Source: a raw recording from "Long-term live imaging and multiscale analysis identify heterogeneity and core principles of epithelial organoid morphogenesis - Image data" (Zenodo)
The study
The authors filmed many mouse pancreas and human cholangiocarcinoma organoids in parallel for up to seven days, to quantify their behaviour at the level of single cells, individual organoids and whole cultures. No treatments were compared.

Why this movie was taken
It is one of many recordings, a crop covering the first time points, inferred to begin shortly after cell clusters were seeded. The culture is from adult mouse pancreas (Rosa26-nTnG), untreated, in extracellular-matrix gel in an FEP-foil cuvette. Grey is nuclear tdTomato; cell outlines and lumen are unlabelled. Both panels show the same 24-plane stack (2 µm steps): left, maximum-intensity projection; right, mean projection (gamma 0.8). There are 20 frames, 30 min apart, 0 to 9.5 h from the first frame. Scale is about 0.34 µm per pixel at full file size, after 3x enlargement. Medium was exchanged about every 48 h, at unknown times. Depth is lost in projection, there is no drift correction, and contrast is fixed. Bright regions saturate, increasingly in later frames, so separate nuclei can merge into white and brightness is not a reliable measure.

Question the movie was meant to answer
How do the position, shape and arrangement of the labelled nuclei and cell groups change, if at all, during the first hours of recording?

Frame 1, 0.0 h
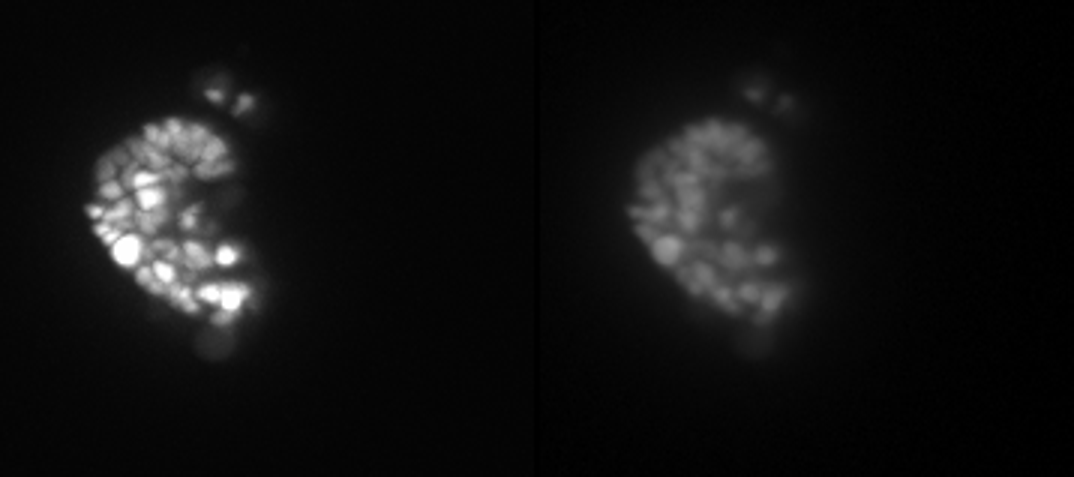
This is a small epithelial organoid grown from adult mouse pancreas, probably from duct-like progenitor cells. In such cultures, seeded fragments typically close into a polarised one-layered sphere: the basal side grips the surrounding matrix, tight junctions seal the cells together, and ion and fluid transport into the lumen inflates it while the cells divide. The Rosa26-nTnG allele puts tdTomato in every nucleus, so the recording reports where nuclei are and how they are packed, while membranes, polarity and lumen must be inferred. The question is whether an untreated fragment reorganises in its first hours.

At the start, several dozen closely packed nuclei form a crescent with an open bay on one side, consistent with a torn, folded epithelial sheet that has not closed. A closed shell with its far side out of the stack or poorly lit could look similar, since depth is lost. Nuclei along the convex edge sit shoulder to shoulder, as in a cohesive epithelium. A few very bright, compact nuclei could be condensed dying cells, mitotic cells or overlapping nuclei; one frame cannot decide. Two small bright bodies lie detached beyond one end, and a faint, smooth round body abuts the other, perhaps a swollen dying cell that has leaked its reporter.

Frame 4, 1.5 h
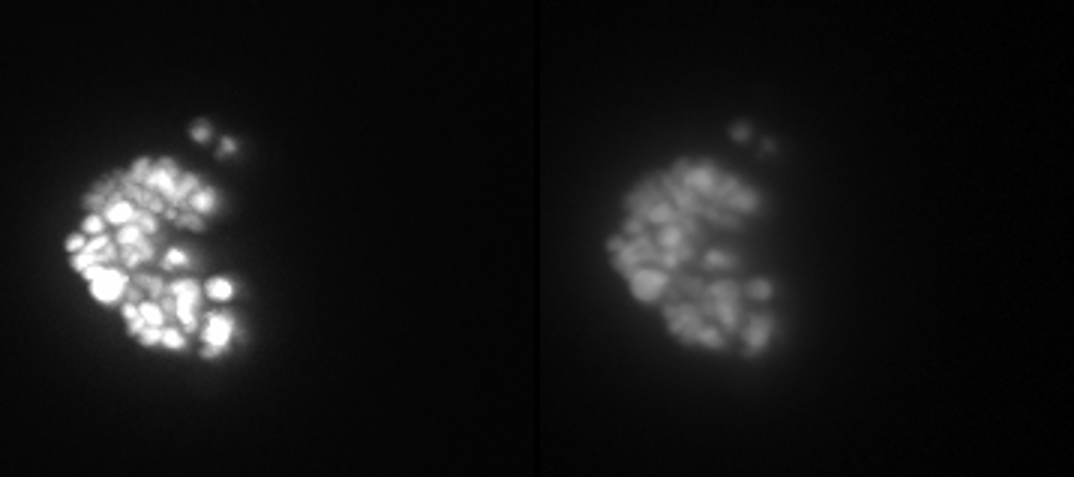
The fragment stays cohesive and open but begins to rearrange locally, while the whole group is carried about 13 µm, mainly along its own long axis toward the lower tip. The detached bodies shift as far or slightly farther in the same direction, mostly within the first hour, so the gel or sample was probably settling; cells crawling independently would not keep step like this.

Beyond that shared shift, some nuclei change neighbours. At the lower end, one nucleus separates from the bright terminal cluster and joins a column of nuclei further in, opening a dark gap. Two bright nuclei in the middle also shift relative to each other, and a notch deepens in the convex edge below the largest bright body. Cells remodelling their adhesions could do this. The group as a whole does not measurably turn in the image plane, though a slight tilt in depth could mimic part of it.

The bay has not closed. The largest bright body stays round throughout without visibly dividing, making ordinary mitosis less likely, though saturation hides its interior. The faint body fades within the first hour, consistent with a dying cell's remnant dispersing or leaving the stack.

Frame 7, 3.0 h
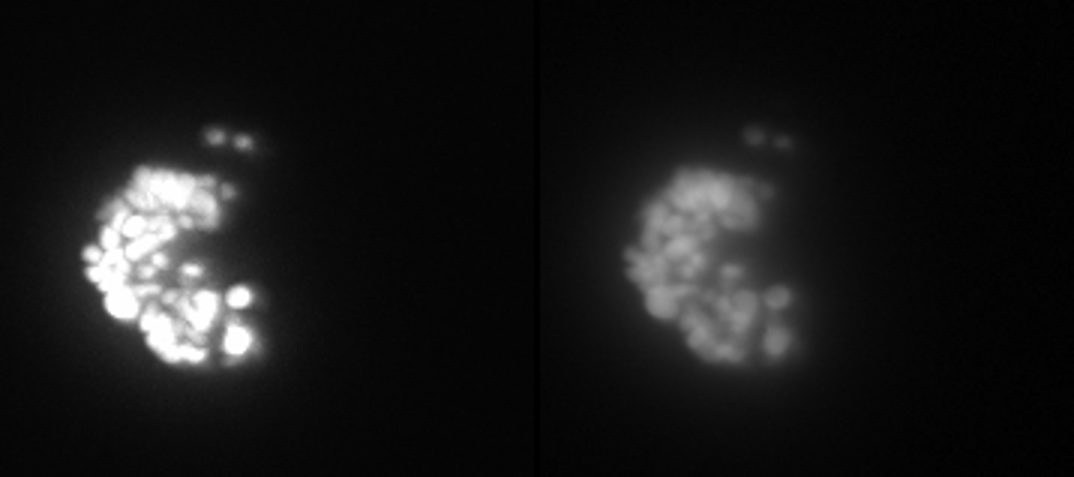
The fragment is still one cohesive, open piece, and its remodelling now shows most clearly in the upper arm. The lower tip and convex flank keep moving with the shared drift, but the upper arm's tip lags. Its nuclei draw into a shorter, blockier mass by 3.0 h, mainly in the last half hour. Cells remodelling their junctions could do this, but the lag would also fit the whole fragment just starting to turn, and tilting of a curved sheet or growing saturation could exaggerate it. One small, dim body appears beside that tip only at 3.0 h; it may be a shed cell or a nucleus turning into view.

Midway along the fragment, nuclei align into a bar beside the bay, probably several neighbours merged by saturation. A dark seam runs from the bay toward the notch below the largest body, already marking off a lower group of nuclei. The bay narrows little, so there is no sign of sealing. The gap to the detached bodies widens by a few micrometres, so drift no longer explains all the relative movement. The largest body stays round and undivided, further weakening ordinary mitosis.

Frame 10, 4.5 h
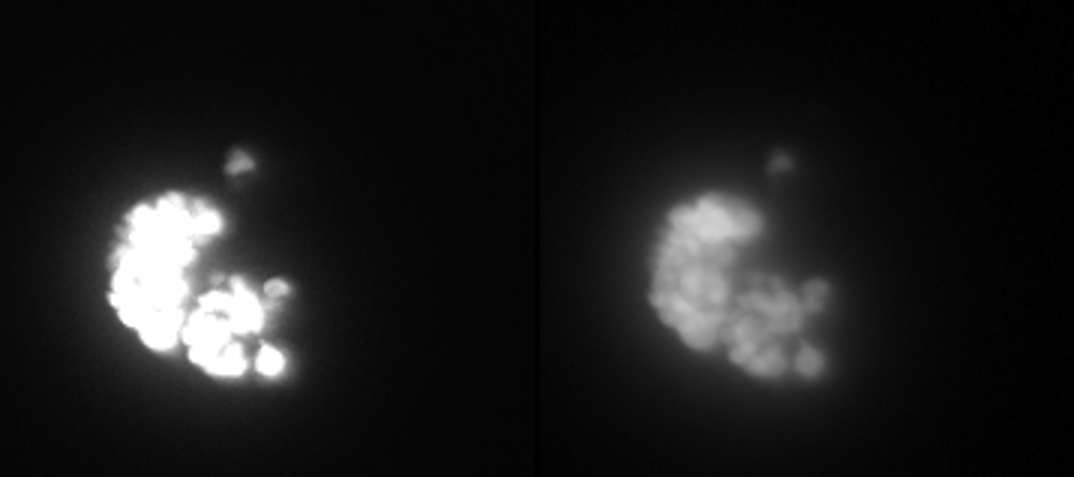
The whole fragment has begun to turn. Between 3.0 and 4.5 h it rotates by roughly 20° in the image plane, about 12° per hour: the convex flank advances toward the lower lobe, the lower lobe sweeps outward, and the bay's mouth swings round with them. The detached bodies drift without following this circular movement, so the sample is not simply rotating. Cells may be driving it by migrating together against the gel, since rotation is common in other matrix-embedded organoids (PMC6514079), but a passive roll cannot be excluded.

Two lobes now stand out on either side of the dark seam below the largest body. The seam was already present and is no deeper in the mean projection, so brightening nuclei make the two lobes look newly separated. Unlabelled cytoplasm may still bridge it.

The bay narrows without sealing. At its lower lip, one peripheral nucleus dims and becomes cap-shaped between 3.5 and 4.0 h, with a fainter fragment beneath it, while its surroundings brighten. Chromatin condensation and reporter leakage in a dying cell could explain this, as could rotation or a move in depth.

The two detached bodies become one clump, perhaps adhering or merely overlapping. The small body beside the upper tip rejoins the arm's outline by 3.5 h, favouring a nucleus turned into view over a shed cell.

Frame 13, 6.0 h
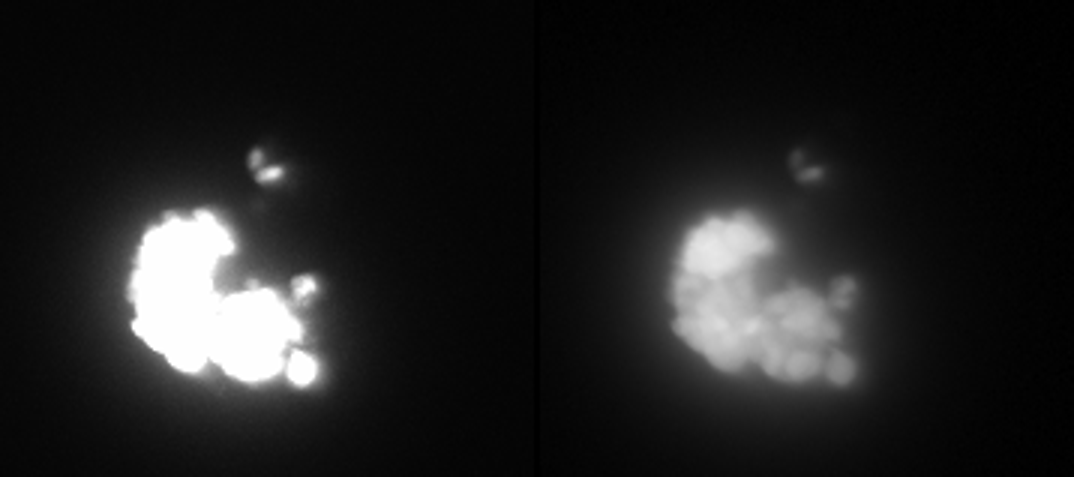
The two lobes are coming back together while the fragment keeps turning more slowly, by roughly 10° over this interval. The lobe bearing the upper arm moves down against the lower lobe as the flank follows round, and the dark seam between them narrows from 5.0 h and is largely filled by 6.0 h, leaving a shallow notch on the outer edge. Saturation helps hide the seam, but it also fills in the mean projection. Cells probably re-form or enlarge cadherin contacts across the hinge, though turning partly out of the image plane could overlap the lobes in depth. The bay narrows only modestly and remains open, its mouth still turned away from its original direction.

The dim peripheral nucleus at the bay's lower lip turns from a cap into a lumpy, brighter cluster by 6.0 h, still apart from its neighbours. This modestly favours apoptotic chromatin fragmentation, though overlapping nuclei remain possible. The round nucleus at the lower tip stays undivided.

The detached pair resolves into two bodies again by 5.5 h, so at 4.5 h they were overlapping or touching rather than fused.

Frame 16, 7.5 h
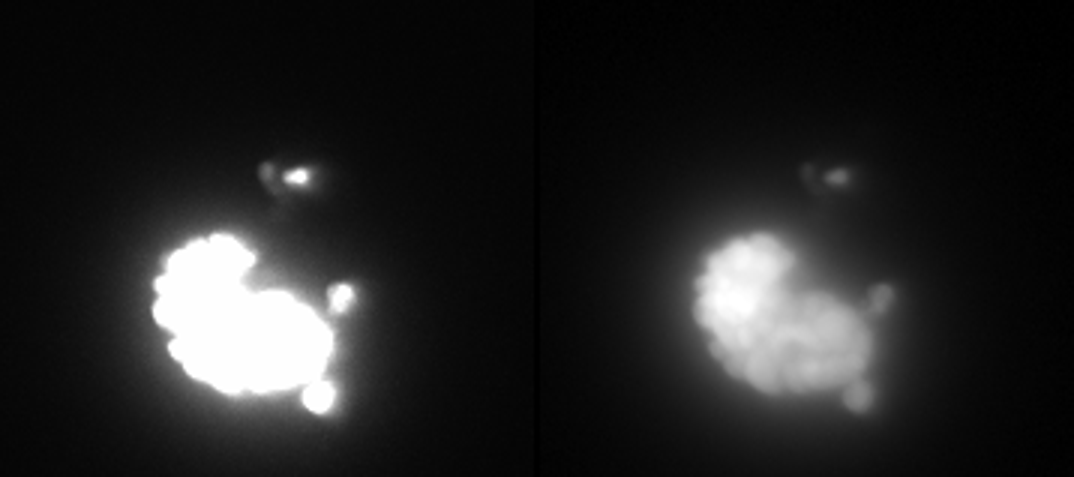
The two lobes have now merged into one continuous mass. Most of the seam had already filled by 6.0 h, and its last traces go between 6.5 and 7.0 h: the lower outer notch and the final pinhole disappear, and the lower lobe gains a smooth outline. Saturation flatters this, but the mean projection also shows packed nuclei across the old hinge, with only a faint line left at 7.0 h. Growing cadherin contacts and cell rearrangement probably reduce the exposed surface, as in other epithelial aggregates. The bay shrinks to a shallow wedge as the upper arm settles toward the lower lobe, but its mouth stays open. The slow turn continues at only a few degrees per hour. A new indentation on the convex flank may be local buckling or just the uneven nuclear edge carried past by turning.

Two peripheral bodies are left out of this rounding. The lumpy one looks brighter only at its peak, not in the mean projection, and stays a few micrometres clear of the lobe; the round, undivided nucleus is displaced to the outer edge, still touching it. They have moved farther apart along the lobe's rim. Weak adhesion of dying or extruded cells would explain both, but no extrusion is resolved. In the detached pair, the brighter body keeps pace with the shared drift while the fainter one lags and dims.

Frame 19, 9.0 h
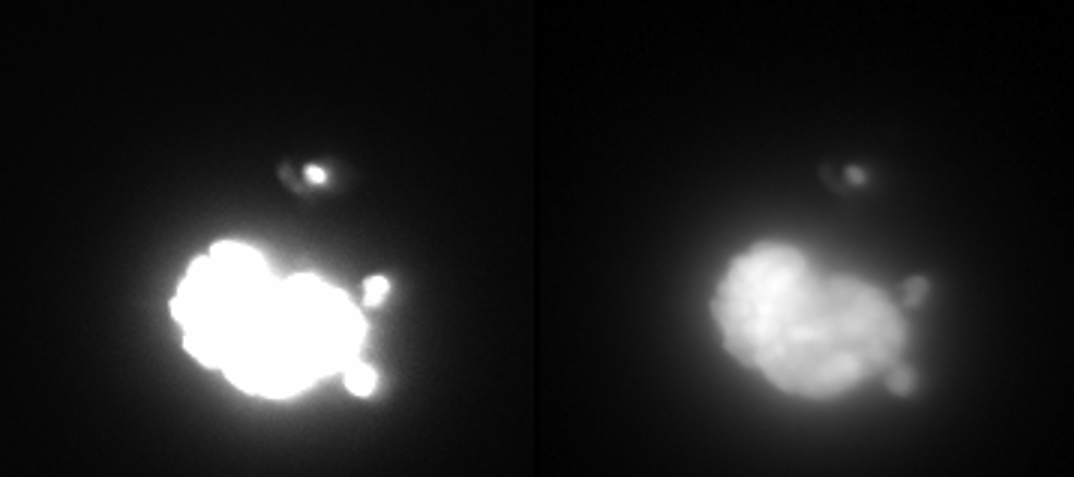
The upper arm is folding into the main mass as the fragment goes on turning, so the bay is being absorbed rather than sealed rim to rim. Its hooked tip persists at 8.0 h but is gone by 8.5 h, leaving only a shallow notch by 9.0 h, and the mean projection agrees. Cells probably enlarge their contacts as the group rounds.

The lower lobe's two peripheral bodies move 12 to 16 µm, two to three times as far as the upper lobe's edge and the brighter detached body, as the lobe swings up toward the arm. This continues the turn in the same sense, by some 10 to 18°, so tilting may also hide part of the bay. The larger outline need not mean growth, as saturation and glare enlarge it and no division is resolved.

The flank indentation smooths by 8.0 h and another appears lower down by 8.5 h, in the direction the flank is turning; the same unevenness may have been carried round. The lumpy body stays separate, and the round nucleus remains undivided and attached by a narrow neck, so neither has been reintegrated. No lumen can be inferred.

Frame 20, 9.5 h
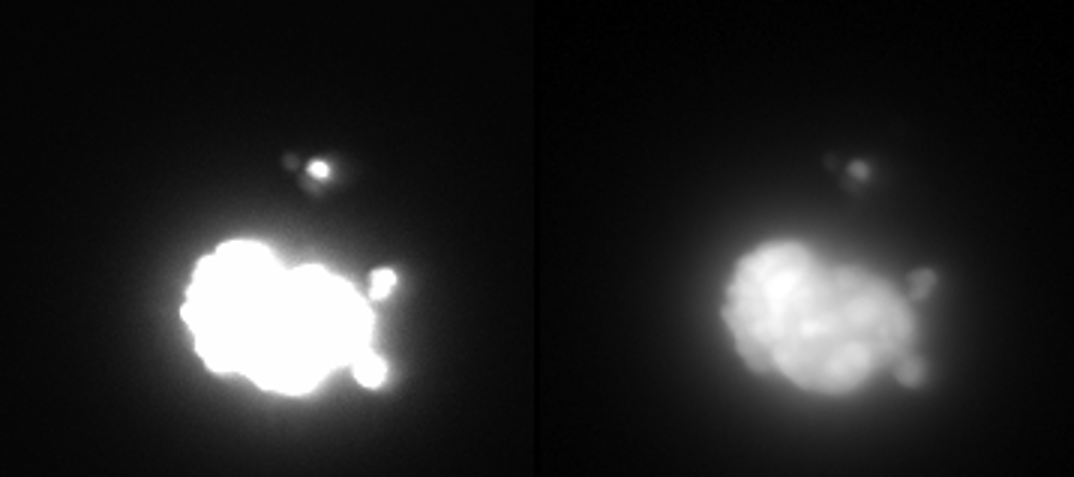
The fragment ends the recording as one mass with its bay almost filled and still turning by a few degrees. The lower lobe swings toward the former upper arm while the top of the other barely moves, so the notch left by the bay becomes shallower, and the mean projection agrees. Part of that rise is shared drift, because the detached pair rises too. The lower flank indentation widens, so the two-lobed form has not fully rounded.

The clearest new change is outside the mass: the fainter detached body, a curved streak at 9.0 h, is now two dim spots beside its brighter partner. Fragmentation of a dying nucleus would fit, though the pieces may simply have turned or shifted in depth. The lumpy body lies closer to the lobe without clearly rejoining it, and the round nucleus stays attached and undivided.

Over 9.5 h, an open, crescent-shaped fragment has turned by roughly 45 to 60°, nearly all of it after 3 h, and folded its bay away. Its longest dimension has not shrunk, so it has filled in rather than contracted. The recording shows no resolved division and cannot establish epithelial closure or a lumen.

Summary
Pancreas organoid cells form a cohesive epithelium, probably held together by cadherin junctions. Nuclear tdTomato shows only where their nuclei sit. At 0 h, several dozen nuclei form a crescent around an open bay, consistent with an unclosed or folded sheet. Over the first 3 h the group drifts without turning, mostly in the first hour, while nuclei near the lower tip change neighbours. From about 3 h the whole fragment turns in the image plane, fastest (about 12° per hour) until 4.5 h and by roughly 45 to 60° in all by 9.5 h. A dark seam that separates two lobes fills mostly between 5.0 and 6.0 h, with its last traces gone by about 7.0 to 7.5 h. The bay shrinks throughout, the upper arm's hooked tip is lost by 8.5 h, and only a shallow notch remains. Growing contacts and cell rearrangement probably drive the filling-in, with tilt contributing to the apparent shape. Tension is not reported here; in DLD-1 epithelial aggregates, which begin rounding some 5 h after seeding, cadherin-linked α-catenin was needed but myosin II was not (PMC10511042). A few bodies remain outside, some probably dying. No division, sealing or lumen is resolved.

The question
The movie answers it partly. The nuclear group clearly changes position, orientation and arrangement: an open crescent at 0 and 3.0 h, a turned two-lobed form at 4.5 h, a nearly continuous mass at 6.0 h, one with a shallow wedge at 7.5 h and a notched mass at 9.5 h. The main mass keeps a longest dimension of about 70 µm while its axis swings round, so it does not contract; its bay fills, and the mean projection agrees. Individual rearrangements are readable mainly up to 3.0 h, before nuclei merge into white. Shared drift explains part of the displacement, and projection cannot separate true folding from tilting. Changes in individual nuclear shape, and whether the epithelium closed, remain largely unanswered.

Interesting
1. The fragment starts to turn at about 3 h. The turning is clear in the nuclear pattern and is not shared by the detached bodies, which follow only the drift. Collective migration against the gel could drive it, as rotation is frequent in chick intestinal organoids (PMC6514079), but a passive roll is possible. I am confident of the movement, not of its cause. Beads in the gel, 3D tracking and an actin or myosin inhibitor would test it.

2. The lumpy body and round nucleus at the periphery stay outside the rounding mass. From 4.0 h they circle its centre by only some 15 to 25° while the mass turns roughly 35 to 50°, as if loosely attached. Weakly adhesive, dying or extruded cells could behave this way. Their exclusion is clear, their fate uncertain; the round one never visibly fragments. A live caspase-3 reporter with a membrane dye would distinguish these.

3. The main mass becomes roughly three times brighter in the mean projection, while the two peripheral bodies hardly change. Living cells may be accumulating reporter that dying cells cannot make. My confidence is low: the brighter detached body also brightens markedly, and stacking of nuclei in depth, entry into the stack and changing illumination would all raise the signal. Unsaturated 3D measurements per nucleus, with a constant reference label, would test it.

